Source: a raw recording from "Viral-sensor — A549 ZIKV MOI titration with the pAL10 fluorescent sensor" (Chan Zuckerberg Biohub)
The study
Live A549 human lung adenocarcinoma cells carrying a fluorescent Zika-virus sensor were filmed on a Dragonfly confocal, in an uninfected control well and in wells given Zika virus at MOI 0.2, 1 or 5 (16 fields per condition).

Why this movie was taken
It is one field of the MOI 5 well (04) in this titration, part of a viral-sensor timelapse collection; it was not chosen for what it shows. Left: confocal fluorescence, white = pAL10. From general knowledge, not the record, such flavivirus sensors are anchored in the endoplasmic reticulum and move into the nucleus once the viral protease cuts them. Right: label-free phase of the same field, one plane. 100 frames, 30 min apart, 0 to 49.5 h after the first frame; the time since infection is not recorded. 0.412 µm per pixel. Fluorescence is a projection that may not span the cells' whole depth, shown at fixed contrast with gamma 0.7; the brightest parts can saturate. Bleaching, drift and focus are uncorrected. Fields of one well may overlap, so they are not independent replicates.

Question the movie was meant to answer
Do the sensor's distribution and brightness, and the cells' appearance, change over time in a well given Zika virus at MOI 5, and if so, when and in which cells?

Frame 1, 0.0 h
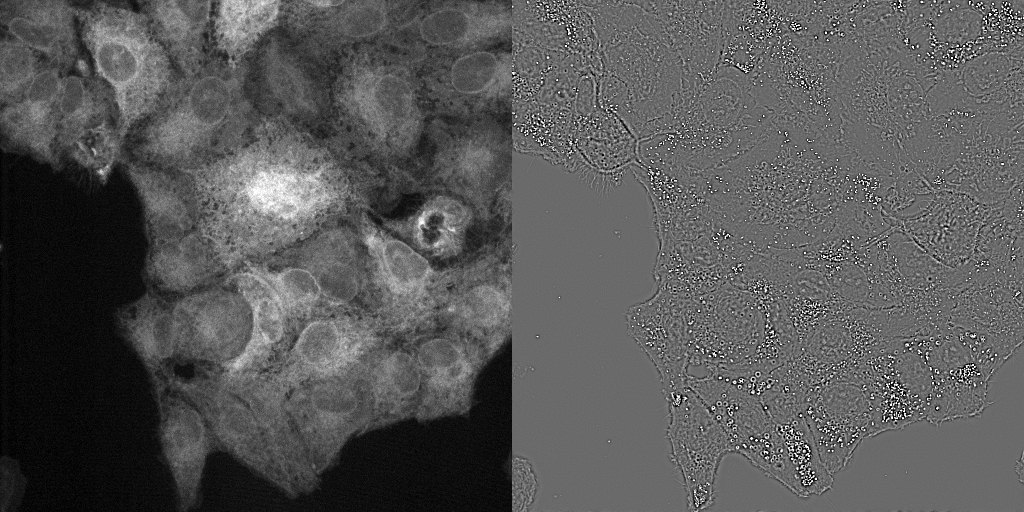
These A549 lung epithelial cells form a cohesive sheet with free edges, and each carries pAL10, a Zika sensor that should sit in the ER membrane. Zika virus translates its polyprotein at the ER and remodels those membranes into replication compartments. There the viral NS2B-NS3 protease cuts the polyprotein. In sensors of this type it also cuts the tether, freeing a fluorescent fragment to enter the nucleus (as in a related ER-anchored reporter, PMC9640912), so nuclear signal would report protease activity inside a living cell. The film asks which cells make that switch, when, and whether damage follows.

At this point most cells appear to hold the sensor uncut: pAL10 fills a mesh-like cytoplasm, outlines many nuclear envelopes, and leaves most nuclear interiors dimmer than the surrounding ER. Expression differs between cells. One broad cell is brightest over its centre, but overlying ER could produce that in a projection, so it is not clear evidence of cleavage. A smooth, rounded body beside a crescent-shaped cell is probably a thick neighbour pressing in. Most cells are flat and spread, with refractile granules, probably lipid droplets or other vesicles. One compact cell has rounded up with bright ER ringing a dark, irregular centre, the appearance of mitosis, when chromosomes displace the ER. Because time since infection is unknown, early infection cannot be excluded.

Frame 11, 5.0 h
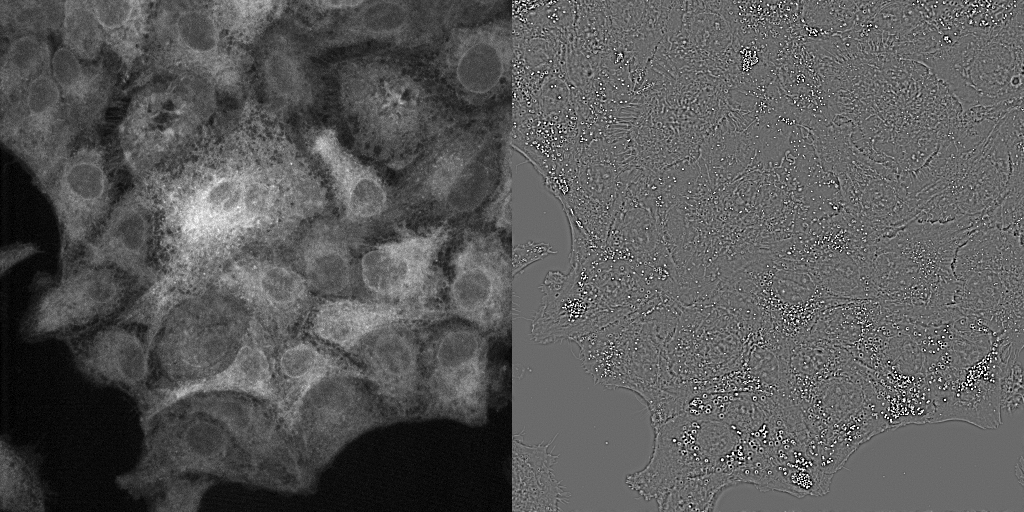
The sheet is still growing and migrating, and the sensor still looks largely uncut. The rounded mitotic cell has divided by 0.5 h, and its two round daughters flatten and regain nuclear outlines by about 2.5 h. A second cell, lower in the sheet, rounds up at 2.5 h and is replaced by two smaller cells by 3 h. Two more, with intact nuclear outlines at 4 h, now have dark, irregular centres crossed by bright strands, probably ER pushed aside by chromosomes and spindle after the nuclear envelope broke down.

In interphase cells, pAL10 remains in the ER and nuclear rim, with nuclei dimmer than the perinuclear cytoplasm. The brightest cell now shows two dim, rimmed nuclear profiles, supporting overlying ER as the source of its earlier central signal. Cells at the left margin extend protrusions and advance into open space. Infection may be too early to produce detectable protease, or absent from these cells.

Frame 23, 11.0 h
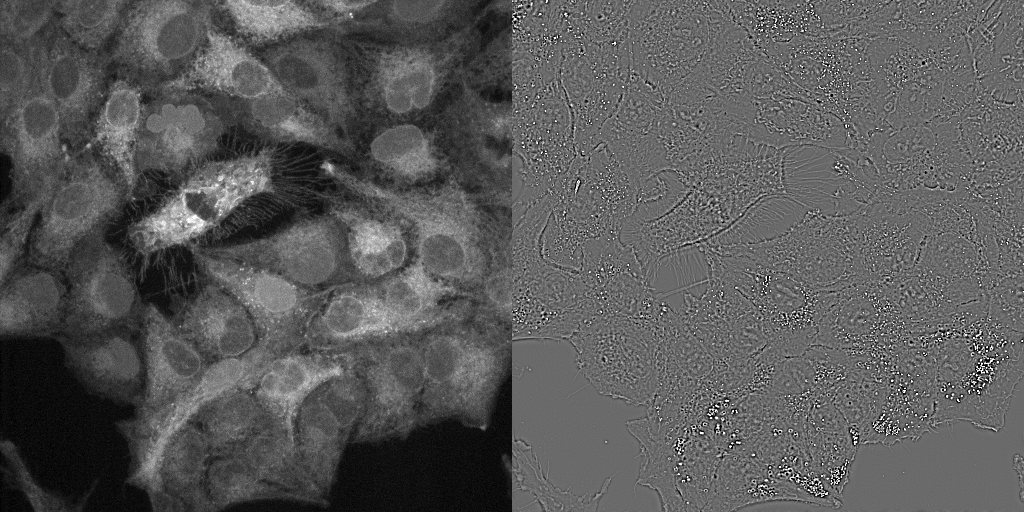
The first convincing sensor switch is under way: pAL10 signal is filling nuclei in a subset of cells, consistent with active NS2B-NS3 cutting the ER tether. The clearest is an interphase cell just below centre, whose nucleus is dim at 9 h, matches its ER at 10 h and outshines it by 11 h. Having stayed in interphase, it did not gain this signal through mitotic nuclear breakdown. The lobed nuclei above the brightest cell fill too, while many neighbours keep dim, rimmed nuclei, so timing varies between cells.

The brightest, multinucleated cell enters mitosis. Its nuclear profiles are still rimmed at 10 h but have dispersed by 10.5 h, and by 11 h the cell has contracted on retraction fibres, the adhesions left by mitotic rounding, around a dark, sharply bounded area free of ER that is probably its chromosome mass. Its earlier nuclei showed no filling, so it divides without having visibly switched.

Both earlier mitotic cells divided by 6 h, as did the thick rounded cell lower left. Several daughters reassembled lobed nuclei, suggesting chromosome missegregation, not necessarily viral. More divisions, at the lower edge near 7.5 h and right of centre near 10 h, show the sheet is still cycling.

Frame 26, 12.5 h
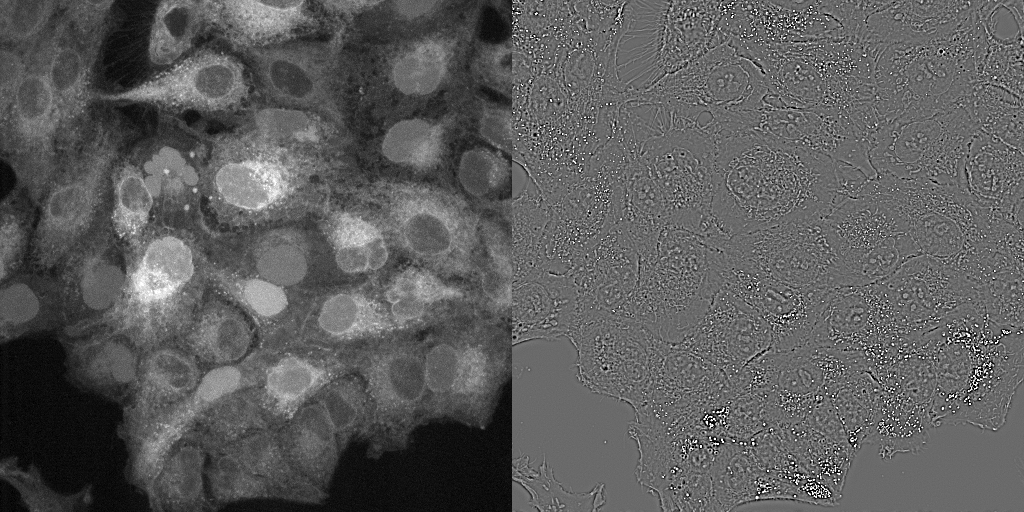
The multinucleated cell completes its division and its daughters switch quickly. By 11.5 h it has become two round daughters, which spread back into the gap and have rimmed nuclei by 12 h. The mother had at least three nuclear profiles and each daughter has one large nucleus, suggesting that the chromosome sets shared one spindle.

Both daughter nuclei then fill evenly with pAL10 by 12.5 h, while bright ER remains beside them. Cleaved fragment, made before or after division, is probably being imported into the re-formed nuclei. Mitotic mixing could contribute, so these cells are weaker evidence than interphase switches.

The interphase cell just below centre supplies that evidence: its nucleus stays bright above a dimmer, punctate cytoplasm. An elongated cell lower in the sheet also gains a distinct bright nucleus, while several neighbours keep dim ones. Near the top, another cell is in mitosis: its nuclear outline is intact at 11.5 h and breaks up at 12 h, and by 12.5 h it has contracted on retraction fibres around a dark chromosome mass.

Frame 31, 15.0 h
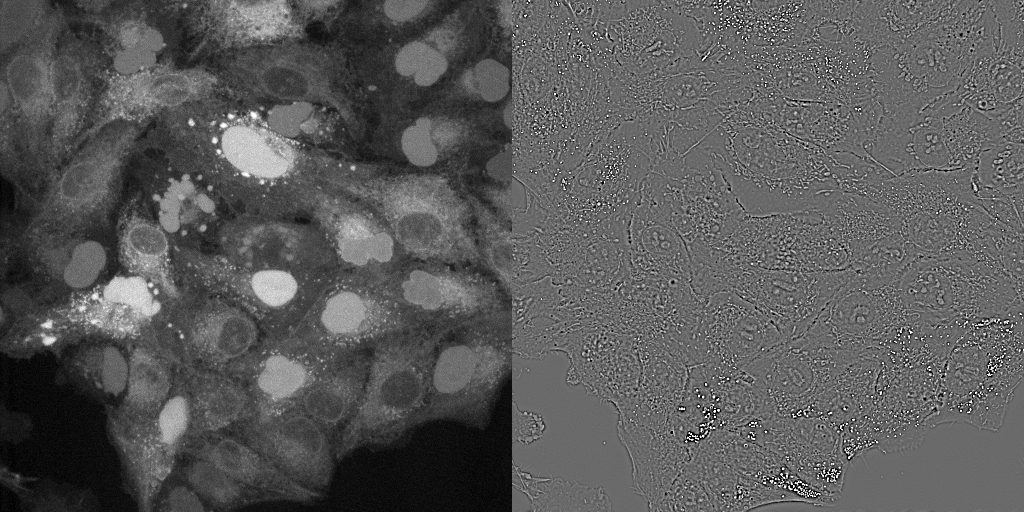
Protease activity is probably spreading through more of the sheet. Several interphase cells right of centre and lower down had nuclear rims or ER-level nuclear signal at 12.5 h, and now have evenly bright nuclei, while others keep dim, rimmed ones.

In the strongest responders the cytoplasmic pAL10 mesh also gives way to bright puncta. Both daughters of the large cell show puncta by 13.5 h, and their nuclei outshine most of the remaining cytoplasm by 15 h. Cleavage would drain the ER pool; the puncta may be remodelled ER or degraded sensor.

Nuclei are deforming too. The lower daughter's ER gathers into a ring beside its nucleus at 13 h, and that nucleus is lobed by 15 h; other filled nuclei become notched. In other Zika-infected cells, ER clusters converge into large perinuclear replication compartments (PMC10754076), which could press on a nucleus, so this fits but is not proof. The chain of nuclear lobes separates further around a granular centre.

One filled central nucleus fades by 14.5 h, then leaves a patchy dark area, probably mitotic envelope breakdown. The top cell in mitosis at 12.5 h has divided: one daughter has re-formed a smooth nuclear outline by 13.5 h. No cell has clearly lysed.

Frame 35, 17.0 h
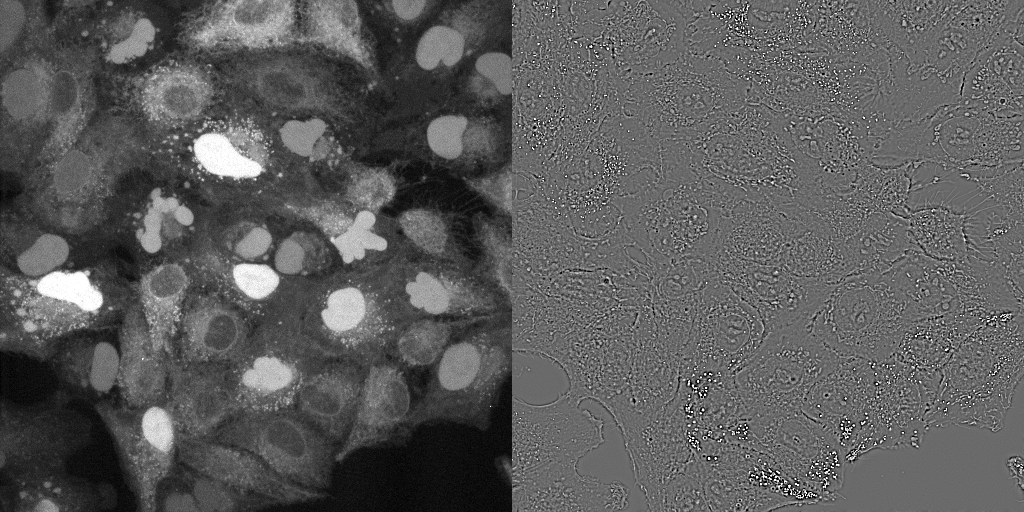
Three divisions now help separate protease cleavage from mitotic mixing. The central cell whose filled nucleus dispersed by 15 h was indeed in mitosis: it yields two daughters at 16 h, and both have distinct pAL10-filled nuclei by 16.5 h. They probably inherited already cleaved, soluble fragment and re-imported it as their envelopes re-formed. Two cells with dim nuclei, one right of centre and one at the lower edge, also round up and divide, but their daughters show no comparable filling at 17 h. Division alone therefore does not quickly fill nuclei, although these daughters are very young.

Elsewhere, two rimmed interphase nuclei on the left rise to or just above ER level, probably early switches. In the two strongest responders the nuclei brighten while many large puncta shrink or fade, consistent with continued cleavage and import. The upper one curves around a granular ER mass, and a nucleus right of centre becomes branched, supporting pressure from reorganised perinuclear membranes. None of these infected-looking cells has visibly lysed.

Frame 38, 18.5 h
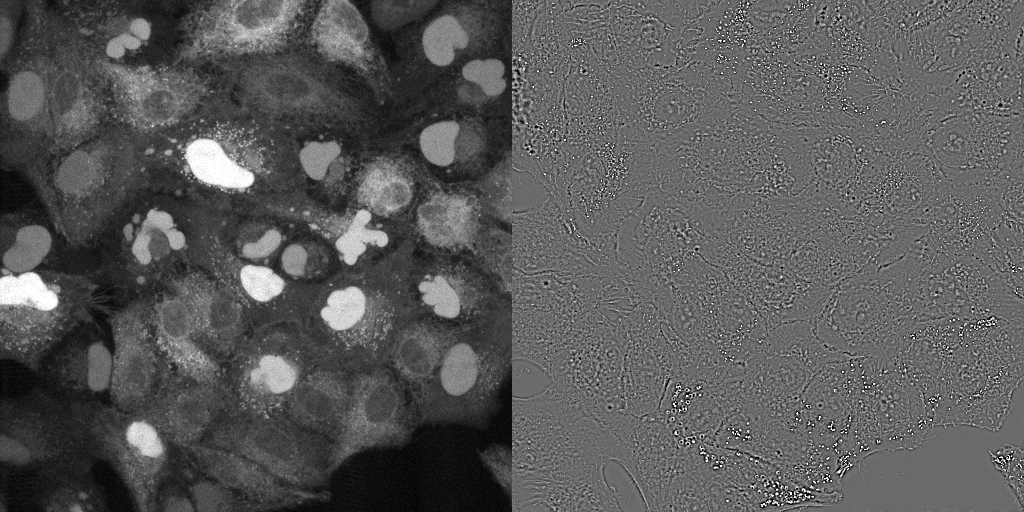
The right-of-centre daughters strengthen the evidence that division alone does not fill nuclei. Both have spread and re-formed nuclear outlines by 18.5 h, yet their interiors stay dimmer than the surrounding ER. They probably contain mostly uncut pAL10, although low or early protease activity could escape detection.

In cells that have already switched, the main change is in the nucleus. The chain of lobes on the left hugs a compact, rounded mass more tightly and has small pAL10-filled bodies beside it. Kidney- and heart-shaped nuclei farther right cup similar smooth domains, and two previously rounder central nuclei gain notches. Because these domains retain moderate pAL10 signal, they are probably gathered ER membrane, possibly viral replication compartments, pressing into a pliable envelope. Cytoskeletal pulling is another possibility.

The brightest left-hand cell shifts outward, leaving retraction fibres on its inner side. This could be migration or partial loss of adhesion; its nucleus keeps the fragment, so nuclear leakage is not evident. No switched cell inside the field visibly lyses, but a refractile, granular cluster appears at the left field edge at 18.5 h and may be the margin of a dying cell that lies mostly out of view.

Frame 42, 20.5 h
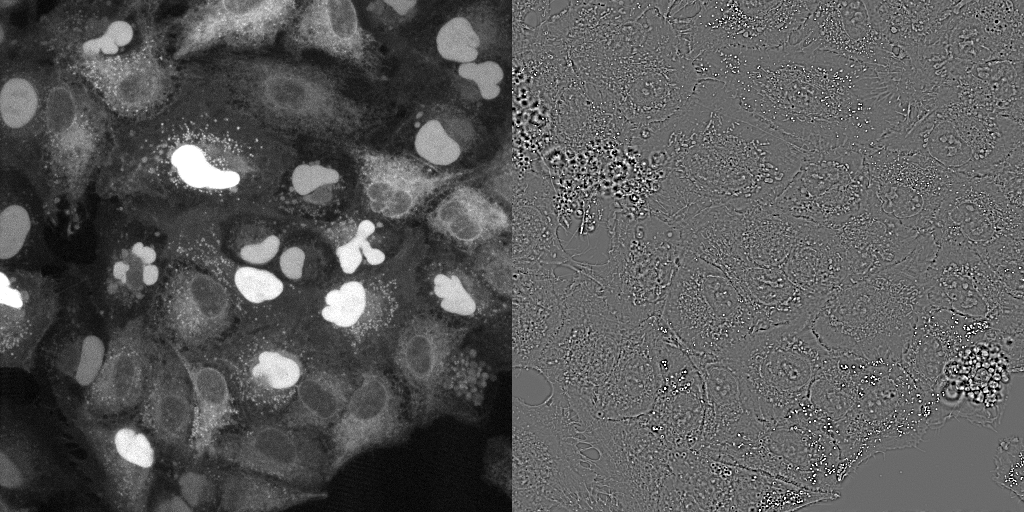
The first clear deaths begin in cells whose nuclei already held cleaved pAL10. The left-hand cell with a nucleus just above ER level, probably one of the early switches noted at 17 h, is flat at 19 h and a cluster of blebs on retraction fibres by 19.5 h. The cell at the lower right keeps its evenly filled nucleus through 20 h as its edge contracts, then becomes a similar cluster by 20.5 h. This rapid shrinkage and blebbing resembles apoptosis, although caspases are not reported here. Dim pAL10 remains in the blebs without a distinct nucleus, so the nuclear compartment has probably broken down.

The brightest nuclei survive, so sensor brightness, which also depends on expression, does not predict death. Infection is a plausible cause, but not proven.

The lobed nucleus on the left shrinks into smaller, separated lobes around its smooth domain, suggesting continued compression or early condensation. Several neighbours, including one beside the first dead cell, still have dim, rimmed nuclei.

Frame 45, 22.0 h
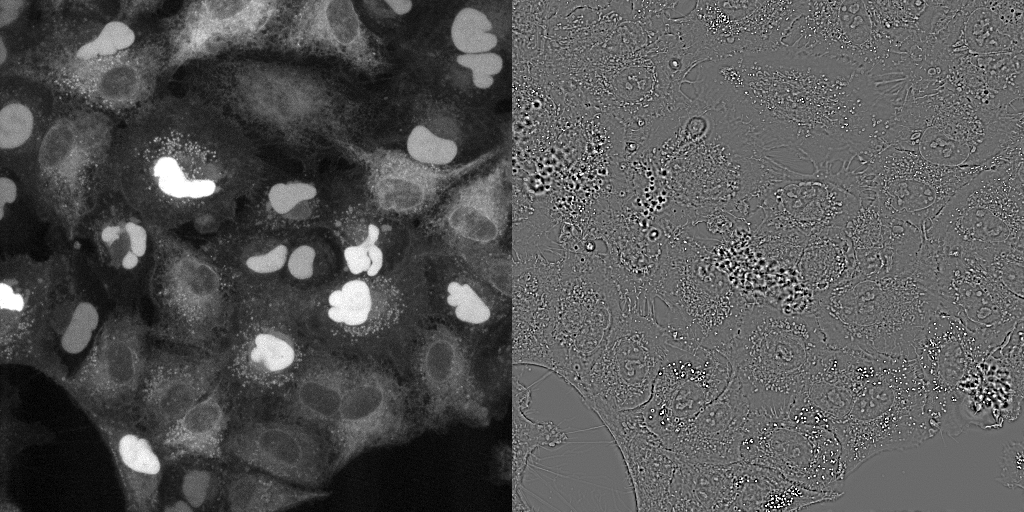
Death now reaches one of the brightly switched cells. The central cell keeps a smooth, evenly filled nucleus at 21 h, but by 21.5 h its body is a blebbed cluster and the nuclear pAL10 signal is gone, leaving only faint granular remnants. Such a fast loss probably means that the nuclear envelope and plasma membrane failed and the soluble fragment leaked out, though movement of a shrunken nucleus out of focus could contribute. This nucleus was angular and notched at 19.5 h but rounded out again from 20 h, so deformation can reverse before death and its depth does not mark the moment of failure. Strong nuclear signal offers no protection.

Neighbours survive: two filled nuclei beside it stay intact, and surrounding cells spread over the dark gaps by 22 h. At the lower-left margin, dim cytoplasm withdraws, leaving retraction fibres and an open space bordered by a smooth cell edge; this could be retraction or detachment.

The left-hand lobed nucleus has not condensed as I suggested: its lobes have regrouped into larger bodies around the smooth domain, and several other cells still keep dim, rimmed nuclei.

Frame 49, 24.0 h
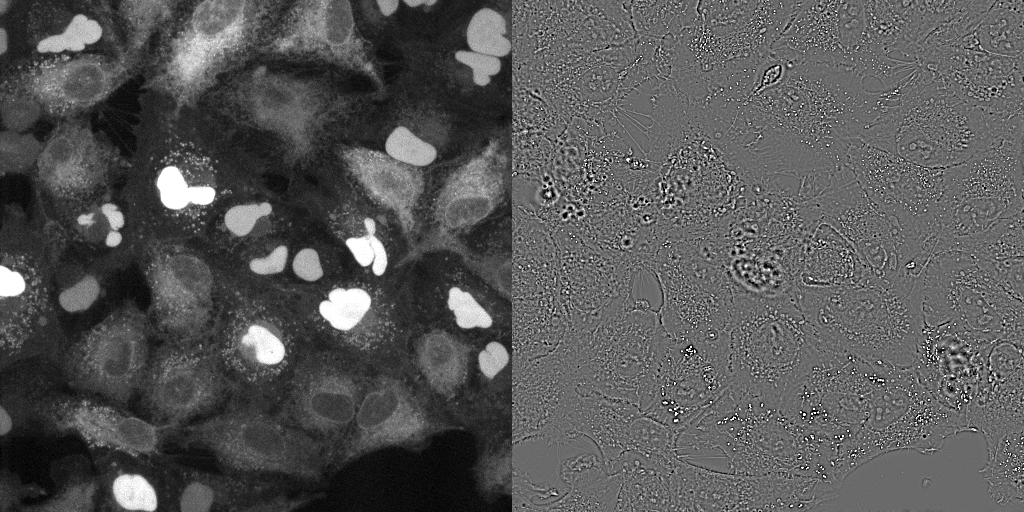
Surviving cells are repairing the sheet, and no new cell clearly dies. The space at the lower left, opened by retraction or detachment, shrinks rapidly from 22.5 h: an elongated cell with a dim, rimmed nucleus stretches into it, and by 24 h cells cover most of it. Elsewhere, blebbed remains draw into smaller clusters as living neighbours occupy the space around them. Cell spreading therefore persists despite probable infection in many cells.

At the left margin, a filled nucleus fades from 22.5 h as its cytoplasm brightens. The cell becomes rounded, then two dim bodies occupy its place at 24 h. This is probably mitosis releasing already cleaved pAL10 rather than death, but the field edge cuts the view.

The brightest nucleus nearly pinches into two lobes joined by fine strands, then the lobes meet again, so it deforms without lasting fragmentation. A central nucleus develops a narrow-necked lobe around a smooth domain, consistent with continued membrane pressure or cytoskeletal pulling.

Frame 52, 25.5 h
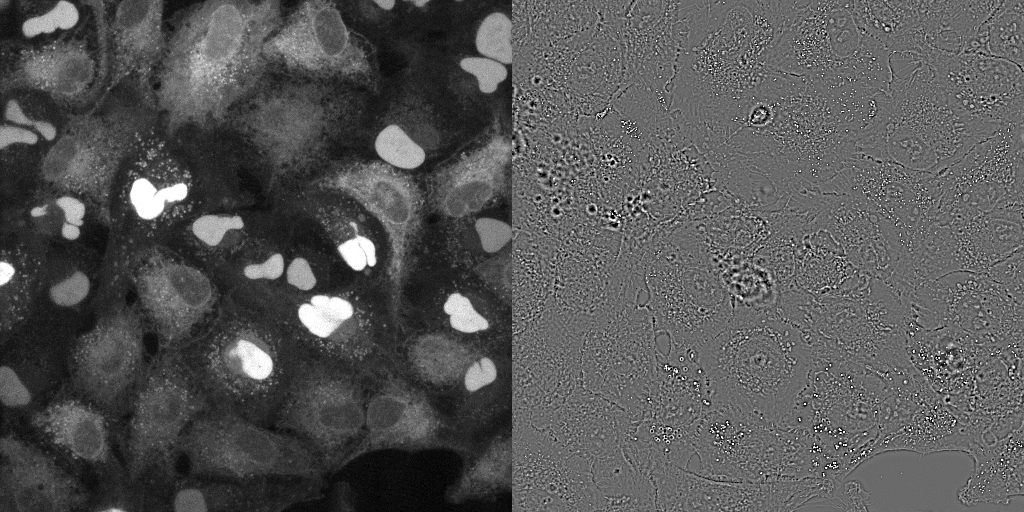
The left-margin division is now clear: the dim pair seen at 24 h has become two irregular, pAL10-filled nuclei by 25 h, one lobed with a thin bridge by 25.5 h. Nuclear refilling within about an hour supports mitosis over death, and probably reflects already cleaved fragment re-entering through re-formed envelopes. The irregular shapes may mean imperfect chromosome segregation.

The sheet keeps closing its openings. Cells now fill the lower-left space, and the remaining gap at the lower edge narrows as its neighbours advance, while many nuclei shift together toward the left and downward, suggesting collective movement, although stage drift could contribute. No new cell clearly dies.

Switched cells are otherwise stable, keeping saturated nuclei, perinuclear puncta and smooth indenting domains; the brightest nucleus thins again at its neck without separating. One of the paired cells above the gap has a nucleus approaching its ER in brightness, possibly an early switch, but other nuclei remain dim and rimmed, so responses are still uneven.

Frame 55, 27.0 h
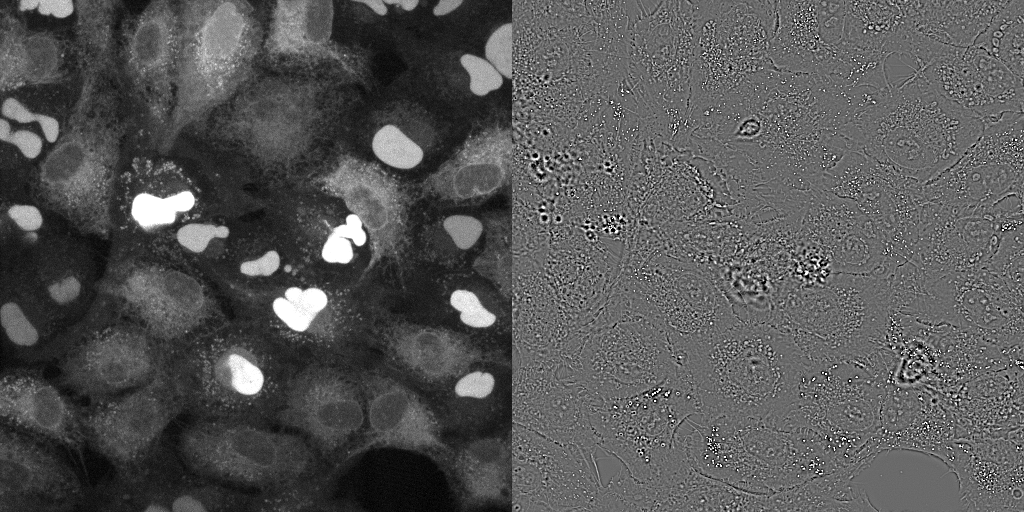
Another switched cell dies, this time with its nucleus visibly breaking apart. The right-hand member of the central pair spared at 22 h holds a smooth, pAL10-filled nucleus at 26 h. By 26.5 h that nucleus has split into rounded bodies inside a granular, blebbing cell, and by 27 h only a few small dots remain among compact debris. This sequence resembles apoptotic nuclear fragmentation, with the cleaved fragment then probably leaking out as membranes failed. The pair are the sister cells born at 16 h, which probably inherited already cleaved fragment from one mother; one now dies while the other survives, so death stays asynchronous even between sisters with a shared history.

The brightest nuclei persist. The branched one right of centre extends a side lobe that becomes beaded by 27 h yet keeps its signal, so extreme deformation is not the same as fragmentation. Beside it, a cell with a dim, rimmed nucleus withdraws its long process, probably ordinary migration.

The possible early switch above the gap has not progressed: both paired nuclei remain dim and rimmed. A brighter cell at the top has a nucleus slightly above its ER, perhaps a slow switch.

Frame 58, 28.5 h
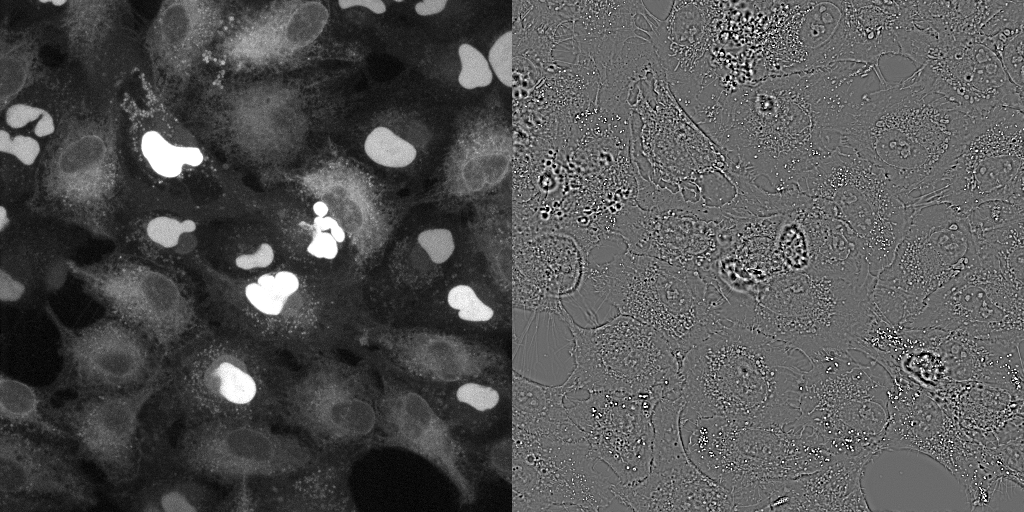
One cell dies while another switched cell enters an apparent mitosis. The top cell I called a possible slow switch stays spread at 27.5 h, then by 28 h is a blebbing cluster around a rounded pAL10-containing body. By 28.5 h only puncta and granular debris remain, and a neighbour with a rimmed nucleus extends over the site. This resembles apoptosis, now in a cell whose nucleus barely exceeded its ER, so a strong switch is not required for death.

At the left, a filled nucleus loses its contrast at 27.5 h as dim, even pAL10 spreads through the cell body, which then contracts into a compact, rounded body by 28 h beside an open gap crossed by retraction fibres. There is no blebbing, and earlier dividing cells dispersed their fragment in the same way, so mitotic envelope breakdown is the likelier reading, with nuclear leakage not yet excluded. A neighbour's filled nucleus moves in from the left edge beside it.

The brightest left-hand cell survives and elongates upward, carrying its puncta into a new process, while the branched nucleus becomes more beaded yet keeps its fragment.

